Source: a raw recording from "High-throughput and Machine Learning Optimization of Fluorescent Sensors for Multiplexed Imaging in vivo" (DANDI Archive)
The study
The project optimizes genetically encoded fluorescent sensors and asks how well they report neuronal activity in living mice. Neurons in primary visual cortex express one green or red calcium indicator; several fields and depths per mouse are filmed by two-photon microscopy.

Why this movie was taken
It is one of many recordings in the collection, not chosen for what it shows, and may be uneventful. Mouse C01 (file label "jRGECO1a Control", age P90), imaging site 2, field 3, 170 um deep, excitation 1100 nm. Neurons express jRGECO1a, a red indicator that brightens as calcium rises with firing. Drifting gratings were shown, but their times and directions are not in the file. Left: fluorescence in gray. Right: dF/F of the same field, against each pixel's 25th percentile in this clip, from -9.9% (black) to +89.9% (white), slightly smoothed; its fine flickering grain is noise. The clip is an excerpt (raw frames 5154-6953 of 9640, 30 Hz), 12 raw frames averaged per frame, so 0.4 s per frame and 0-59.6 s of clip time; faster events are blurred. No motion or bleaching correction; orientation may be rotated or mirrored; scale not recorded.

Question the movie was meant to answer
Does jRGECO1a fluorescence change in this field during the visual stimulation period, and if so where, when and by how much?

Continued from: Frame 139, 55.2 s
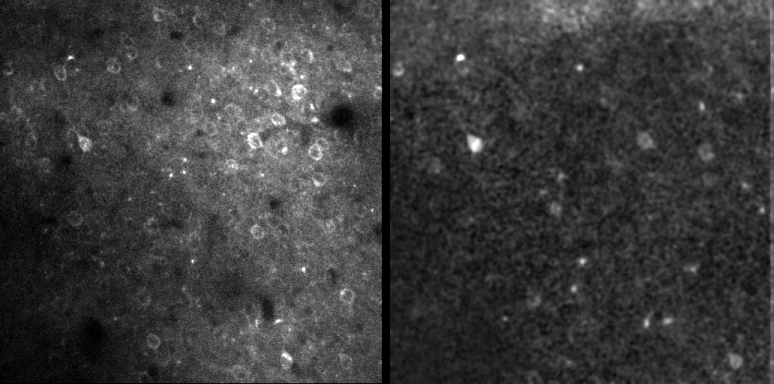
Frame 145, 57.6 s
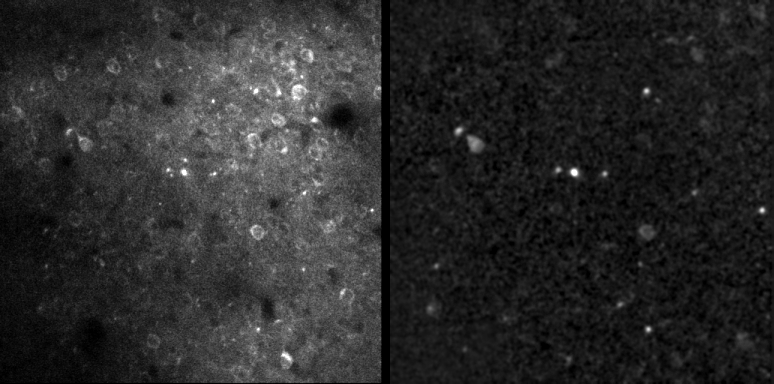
The pear-shaped neuron fires a second, longer bout just as the local network is widely recruited, and both then subside. Its soma dips at 55.6 s, saturates by 56.0 s with its tapering dendrite lit, and peaks more than 200% above baseline at 56.8 s, so continued spiking probably outpaces extrusion. By 57.2 s the dendrite keeps about 30% of its signal and the soma 43%; by 57.6 s the soma is moderate, again dendrite first. The nearby compact spot disappears at 56.0 s as the soma brightens, so this bout is not simply shared movement through focus.

At 56.4 s neuropil brightens across most of the field, about 16% and the strongest rise so far, a margin soma and one beside the large vessel saturate, and thin processes light up. Both somata are moderate at 56.8 s and near baseline by 57.2 s, consistent with calcium clearance. Broad neuropil rises also came near 8.4, 16.0, 32.8 and 48.4 s, multiples of about 8 s. That spacing matches the 4 s blank and 4 s grating used in earlier work with this indicator (PMC4846379), so a visual response is plausible, although other rises fall between them.

By 57.6 s neuropil is dark, while mid-field compact spots brighten independently of it; small active processes fit, and indicator deposits crossing focus remain an alternative.

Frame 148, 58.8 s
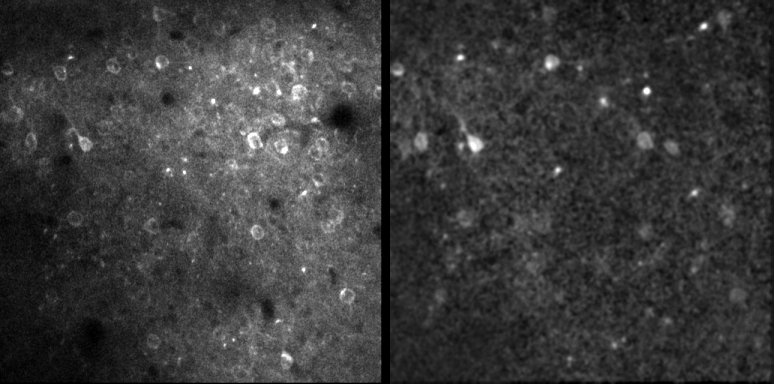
The pear-shaped neuron finishes clearing its calcium and then probably fires a third bout, as the network swings abruptly from deep quiet to wide recruitment. Its soma is moderate through 58.0 s and weak by 58.4 s, when neuropil is almost uniformly dark. By 58.8 s the soma is near saturation and its tapering dendrite is lit again, as back-propagating spikes would produce. Its outline stays visible while weak, favouring real calcium entry.

Neuropil brightens by about 14% almost everywhere in that same bin, the sharpest single step of the recording so far, and several separated somata rise, mostly moderately. This resembles the activation at 52.8 s, so brief shared input again fits, whether from a grating or a spontaneous shift.

In the densely labelled region, one soma rises at 58.0 s, fades at 58.4 s and returns beside a raised neighbour. Its ring persists, so two short bouts are plausible. A strongly raised soma and an edge cell show new rings at 58.8 s, as dim resting cells do when they load with calcium; silent cells show no matching change, so movement is not needed to explain the recruitment.

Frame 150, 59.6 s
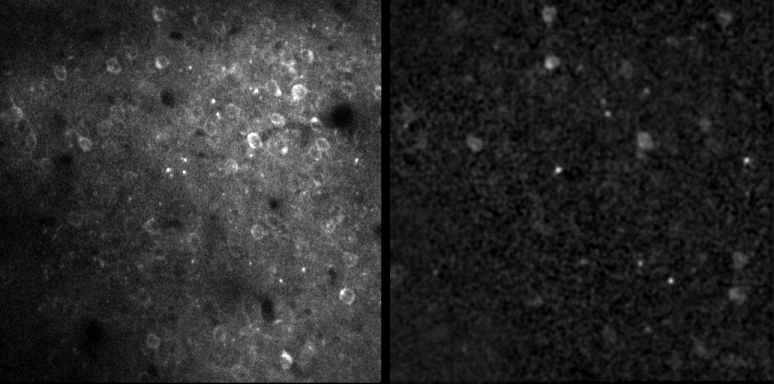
The latest wide recruitment also proves brief, and the clip ends with the network returning to quiet. The pear-shaped neuron stays saturated through 59.2 s with its tapering dendrite lit, so spiking probably continues. By 59.6 s soma and dendrite have both fallen to about 30% of that level, in proportion, so this time the dendrite does not clearly lead. The fall is a little faster than after its previous bout but near the fast end of what other cells here show, so spiking that stopped early in the bin could explain it.

A soma nearer the field margin saturates at 59.2 s and is moderate by 59.6 s with its ring in view, favouring real calcium entry and clearance. An edge soma with a thick process and several margin cells join only at 59.2 s, and most then fade. One densely labelled soma stays moderately raised throughout.

Neuropil remains bright through 59.2 s, then darkens almost everywhere, suggesting that shared input lasted under about a second. One compact spot stays lit regardless, so it need not follow the recruited cells; a deposit or a separately active process would fit. As at 52.8 s, a grating response fits, but spontaneous activity cannot be excluded.

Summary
Layer 2/3 neurons in visual cortex combine thalamic and local input. Their spikes admit calcium into soma and dendrites, jRGECO1a brightens, and pumps then restore baseline. Over this minute, the population worked mostly through sparse, staggered bursts, punctuated by brief wide recruitments. An edge neuron, already saturated at 0.0 s, cleared by about 2 s; nearby cells then took turns until about 8.4 s. After a quiet spell, neuropil and scattered somata rose abruptly at 14.8 s and again at 15.6 to 16.0 s. A mid-field neuron lit its dendritic tree near 18.0 s, border neurons burst at 22.0 s, a neuron with radiating dendrites led a scattered group at 30.4 s, and a tight cluster was active at 32.8 to 33.6 s. Single-cell bursts followed at 35.6 to 37.6 s. Wide recruitment with neuropil came at 48.4, 52.8, 56.4 and 58.8 s, each subsiding within about a second. A pear-shaped neuron fired repeatedly from about 55 to 59 s. Quiet returned between episodes, so extrusion kept pace.

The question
The movie answers this partly. Fluorescence clearly changes: scattered somata, some dendrites and diffuse neuropil brighten. Strong somata pass the display ceiling, reaching about 120 to 220% above baseline in the fluorescence itself; many others rise 30 to 80%, and wide neuropil rises are about 8 to 16%. After a peak, somata typically halve per 0.4 s, in line with the 0.39 s half-decay reported for this sensor in mouse visual cortex (PMC4846379). The best evidence is the edge neuron at 0.0 to 2.0 s, the cluster at 32.8 to 33.6 s and the branching neuron at 52.8 to 53.6 s.

Whether gratings drove this is suggested, not shown. A weak 8 s rhythm runs through a margin band and the pooled somata, and more faintly the neuropil. It matches the 4 s blank and 4 s grating used in earlier work (PMC4846379), and a jRCaMP1b movie of the same dataset follows 8 s strongly. Here, however, the rhythm explains only about a third of the margin band and a tenth of neuropil and pooled somatic changes, and no onset can be fixed without stimulus times. Sideways movement is already removed to within a fraction of a pixel, and silent cells keep nearly the same fine structure, so focal shifts probably explain few of the abrupt changes; brief small ones cannot be excluded.

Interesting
First, lit dendrites often lose signal before their somata (0.8 to 1.2, 30.4 to 30.8, 49.6 to 50.0 and 52.8 to 53.2 s), even as fractions of their own peaks. Others clear in parallel (31.2 to 32.4 and 59.2 to 59.6 s). Faster clearance in thin processes could shorten dendritic calcium signalling. Confidence is fairly good for the order in the first set and moderate for the cause, since a soma near the sensor's limit would also seem to fall late. Fast imaging with a lower-affinity sensor would test it.

Second, neuropil brightens broadly with scattered somata, several times near multiples of 8 s (8.4, 16.0, 32.8, 48.4 and 56.4 s) but also off that beat (14.8, 52.8 and 58.8 s). Visual and state-related input may both contribute. Confidence is good for co-activation and low to moderate for a grating origin. Stimulus times, pupil and running records, and averages over repeated trials would separate these.

Third, compact spots mostly flare on their own, rising quickly and fading more slowly. That favours brief calcium entry into boutons or cut processes over deposits drifting through focus, which should brighten and dim symmetrically. Lysosomal jRGECO1a is reported to be bright but unresponsive (PMC4846379), so it could explain the spots that stay bright at rest, not most flares. Confidence is moderate. LAMP1 co-labelling and a static label to track depth would test this.

